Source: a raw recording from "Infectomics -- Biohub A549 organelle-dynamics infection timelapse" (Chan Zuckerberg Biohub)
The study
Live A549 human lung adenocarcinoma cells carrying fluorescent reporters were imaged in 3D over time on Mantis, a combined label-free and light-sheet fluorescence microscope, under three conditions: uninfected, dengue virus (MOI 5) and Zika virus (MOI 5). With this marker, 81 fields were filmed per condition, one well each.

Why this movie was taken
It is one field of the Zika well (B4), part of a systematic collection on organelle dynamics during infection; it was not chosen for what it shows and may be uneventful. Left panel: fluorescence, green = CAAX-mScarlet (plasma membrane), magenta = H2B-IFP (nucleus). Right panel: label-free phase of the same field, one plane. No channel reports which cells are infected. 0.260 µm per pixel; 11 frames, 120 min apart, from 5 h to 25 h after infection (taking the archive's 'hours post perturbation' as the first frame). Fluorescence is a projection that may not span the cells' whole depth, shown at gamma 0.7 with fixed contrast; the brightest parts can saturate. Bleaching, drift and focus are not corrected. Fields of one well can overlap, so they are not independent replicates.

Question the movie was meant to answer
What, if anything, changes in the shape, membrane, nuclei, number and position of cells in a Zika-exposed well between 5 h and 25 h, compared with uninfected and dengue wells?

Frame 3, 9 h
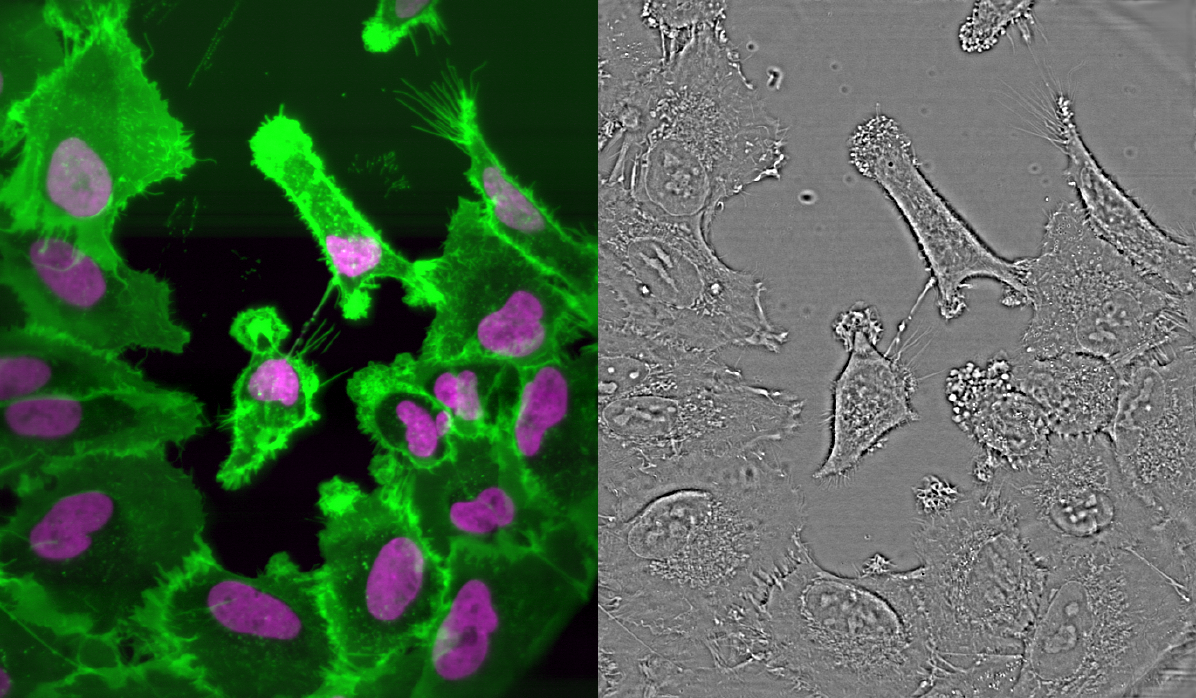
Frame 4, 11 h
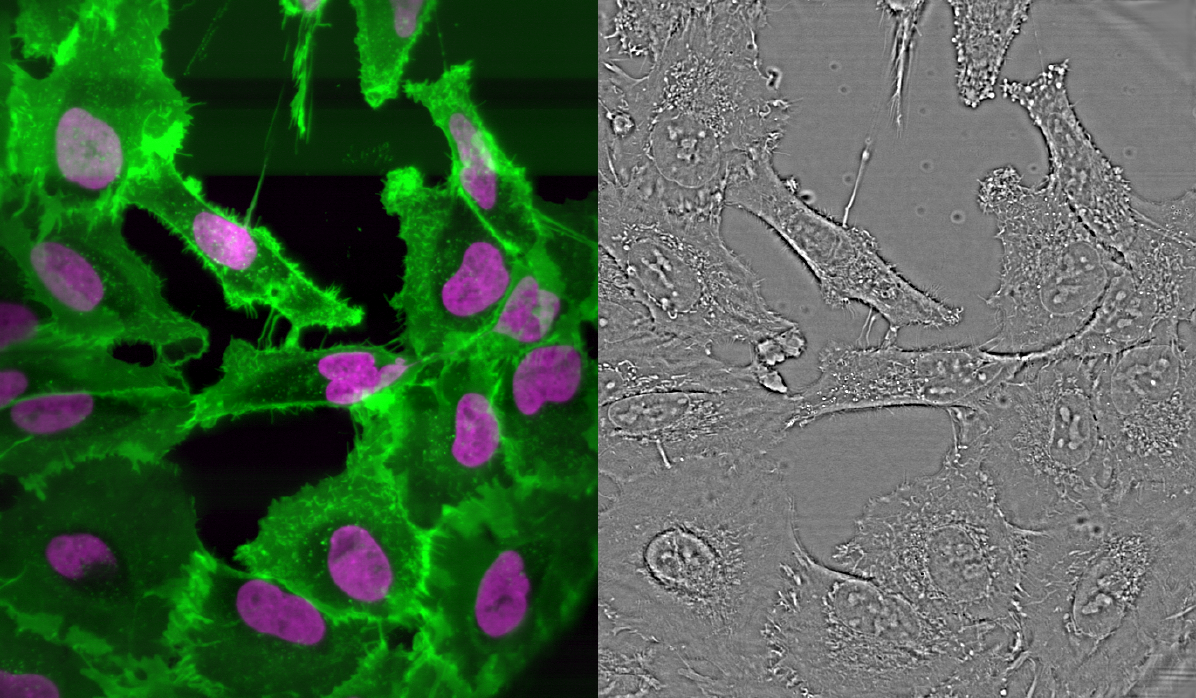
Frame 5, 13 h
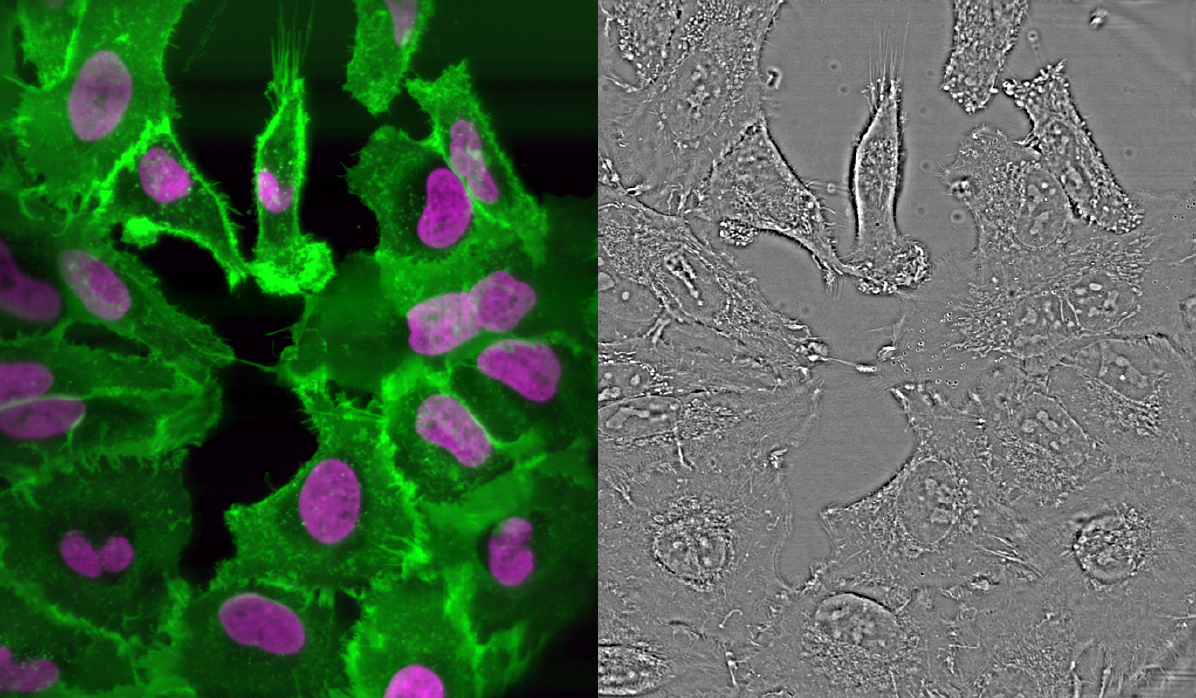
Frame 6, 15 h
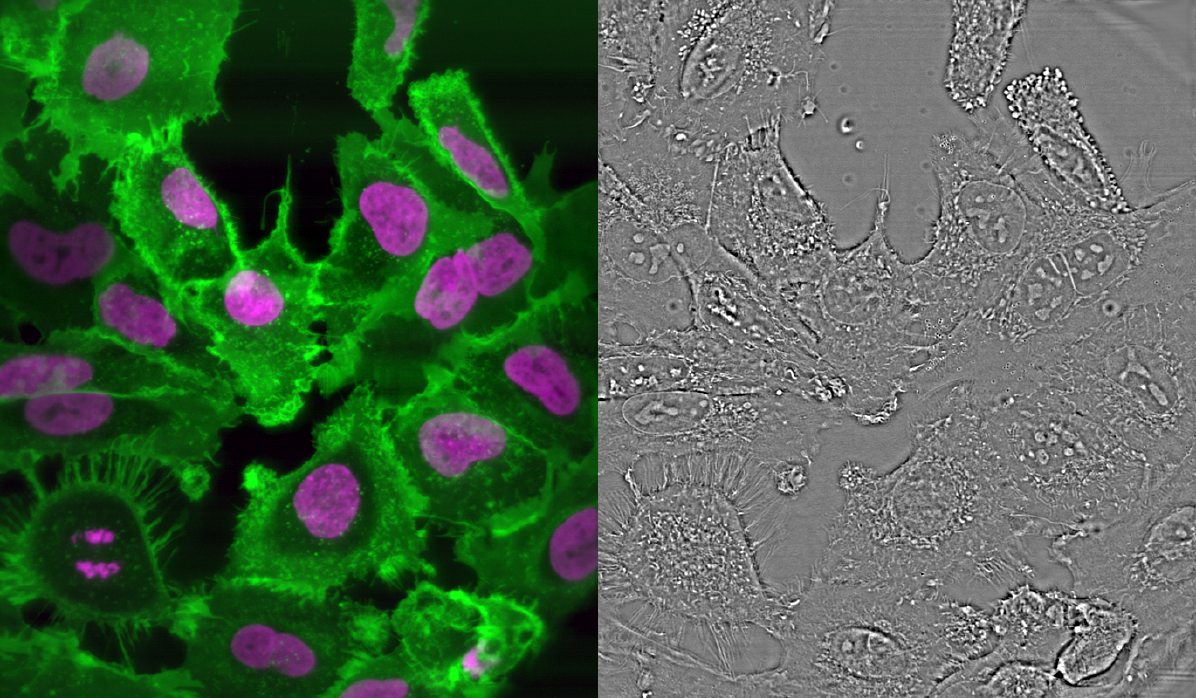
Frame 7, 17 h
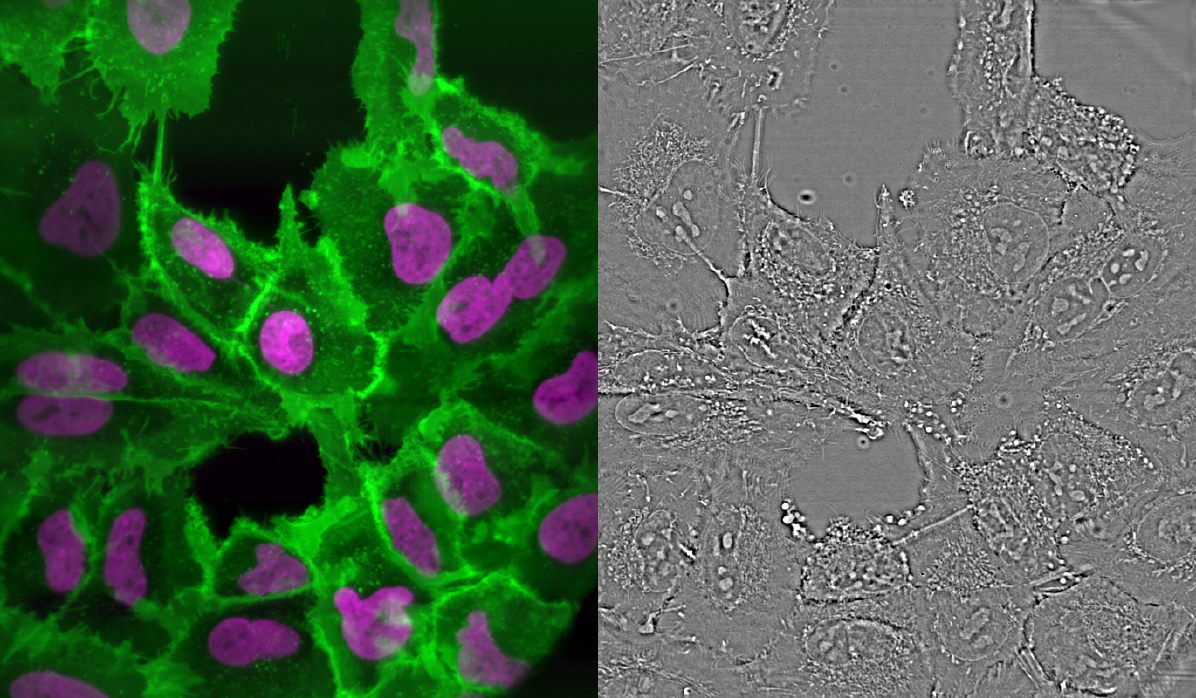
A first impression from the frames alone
A chromatin bridge that apparently outlasts sister separation, reunion and settling, then loses visible continuity at 23-25 h. Frames: an H2B thread joins the two daughter nuclei at 9 h, a strand with fading H2B leaves one nucleus at 11 h, and a thread crosses the CAAX-rich contact at 17-21 h. At 23 h it is faint and slack, and at 25 h it stops short of the left nucleus. Knowledge: chromatin bridges in other cells are reported to last 3-20 h and to delay abscission. Inference: one bridge persisted for 12 h or more while both cells migrated and respread, then possibly broke near one nucleus. Tracking across two-hour gaps is partly inferred and the thread was not visible at 13 h.

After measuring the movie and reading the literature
DNA bridge between sister cells probably lasts hours
In one pair of cells from a faulty division, a thin DNA strand was seen 9 hours after virus exposure and DNA strands again met at their contact from 17 hours on, so one bridge probably lasted about 12 hours, but it was not visible at every time and nothing shows that Zika virus caused it.

When a dividing cell fails to separate a chromosome cleanly, a strand of chromatin can stay stretched between the daughters. One pair of cells here shows this. Decisive tests are missing: no z-stack, no frames between two-hour points, no BAF, midbody or damage marker. Two results speak against continuity: no thread at 13 h, and no H2B above background at the cell contact at 17 and 19 h.

The parent at 5 h already had a large, multi-lobed nucleus with separate round bodies. By 7 h there were two compact daughters. At 9 h an H2B thread joined them inside a membrane tube, about 25 µm long. At 11 h a strand left one nucleus and faded over 20 µm without being traced to a second. At 13 h nothing was seen, with one nucleus partly outside the projection. At 15 h there was a spike. From 17 to 21 h segments from both nuclei met at one contact. Path contrast was 27-33, against a 99th percentile of 8.3 for 1,477 other pairs. Membrane bleed-through predicts under 0.2 levels there, so this is chromatin.

A clear nucleus-to-nucleus line is therefore seen in 1 of 7 frames from 9 to 21 h, plus a marginal one at 21 h. One bridge lasting about 12 h is the simplest account (about 0.7), but it is inferred. Stubs left by a break at 11-13 h are the main rival (about 0.2). Sister identity is also inferred.

The late gap is already there at 23 h, in the left cell, and its stub is gone at 25 h while the rest still crosses the contact. It may be a break (about 0.5). The projection could have produced it: the left nucleus loses area and summed H2B from 21 to 25 h while the right does not, so the left cell may be leaving the imaged depth. The projection could equally explain the missing thread at 13 h. It is unlikely to have made the 9 h thread, which lies in its own membrane tube and is matched in phase.

The field holds a second bridge at 11 h and a third nucleus with a stub. None appeared in 5 other movies. With no infection reporter and one well per condition, cause is untested.

Long-lived interphase bridges are established; the nearest paper opened reports a median life of about 10 h and breakage that needs extension (PMC7347108). What is left as new, loss while short, rests on one pair and an unproven break.

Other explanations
1. The bridge broke at 11-13 h and two stubs later lay facing each other at the rejoined contact (about 0.2). For: no thread at 13 h, H2B at background at the contact at 17-19 h, and a strand at 11 h that fades to nothing. Against: segments end opposite each other at one contact in 3 of 3 frames (17, 19, 21 h), and at 25 h the right segment crosses that contact. A stretched middle can also be too histone-poor to see; PMC8505897 notes that BAF signal, unlike others, is not compromised by stretching.
2. The late pair are not sisters (about 0.07). For: 2 h gaps and unequal nuclear H2B. Against: threads linking unrelated nuclei would be stranger; brightness and position match.
3. Membrane bleed-through or a fibre without H2B (below 0.02 for 9 h and 17-21 h). Excluded by the channel ratio. The far end at 11 h and the 15 h path are not excluded.
4. The 23-25 h gap is projection loss or histone thinning, not breakage (about 0.5). For: only a projection, and the left nucleus is shrinking and dimming in sum. Against: the gap is local and at the same end in 2 of 2 frames, the stub is lost, the rest of the thread stays visible, and left-nucleus median brightness falls only from 158 to 150.
5. A Zika effect (about 0.05, untested). For: bridges seen in 1 of 2 Zika fields and 0 of 4 others; PMC5180086 reports abnormal mitoses in infected neural progenitors. Against: the mother was already malformed at 5 h, the other Zika field shows none, and there is no infection reporter.

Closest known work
- PMC7347108 (Umbreit, Science 2020), opened, passages read; the nearest: bridges persist into interphase with a median life of about 10 h, reach hundreds of µm as cells migrate, and break by actomyosin force, with taut and slack segments. Same: interphase persistence and migration. Differs: induced bridges marked with BAF; bridges held under about 50 µm rarely broke (<10%). Left as new here: only that visible H2B was lost when the nuclei were about 17-20 µm apart, in 1 pair, after probable earlier stretching.
- PMC8505897, opened, passages read: bridges may break in mitosis or remain until interphase; BAF signal survives stretching.
- PMC6258172, opened, passages read: reviews dicentric bridges, nuclear envelope rupture and TREX1 degradation.
- PMC2851613, opened, passages read: HeLa H2B-GFP time-lapse with bridges, buds and micronuclei, and abnormal later mitoses. Resembles the malformed mother.
- PMC5180086, opened, passages read: Zika raises abnormal mitoses in neural progenitors; different cell type, bridges not named in the passages read.
- PMC12528419 and PMC12940321, not opened, abstracts only: tension sensing and actin stabilise bridges in cytokinesis.

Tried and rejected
- The first thread profile was contaminated by nearby nuclei (noise estimates 33, 23 and 38 at 9, 17 and 21 h, so no pixel passed 3 SD in those frames; at 25 h only 4% did). The 9 h profile was redone on a clean segment. In a check the side null is still contaminated at 21 and 23 h (107 and 34).
- A ridge detector found membrane and puncta in every movie and was replaced by nucleus-to-nucleus path scores with a null. That score recovers the thread seen by eye at 9, 17, 19 and 21 h and the second bridge at 11 h, but it can pass a partly broken thread (23, 25 h), so it does not test continuity.
- A faint long line in an uninfected movie at 11-13 h was a CAAX fibre.
- The 4 control paths above 12 were nuclear or frame edges.
- Summed H2B as proof of descent was rejected: rounded cells leave the projection and the 5 h nucleus saturates.

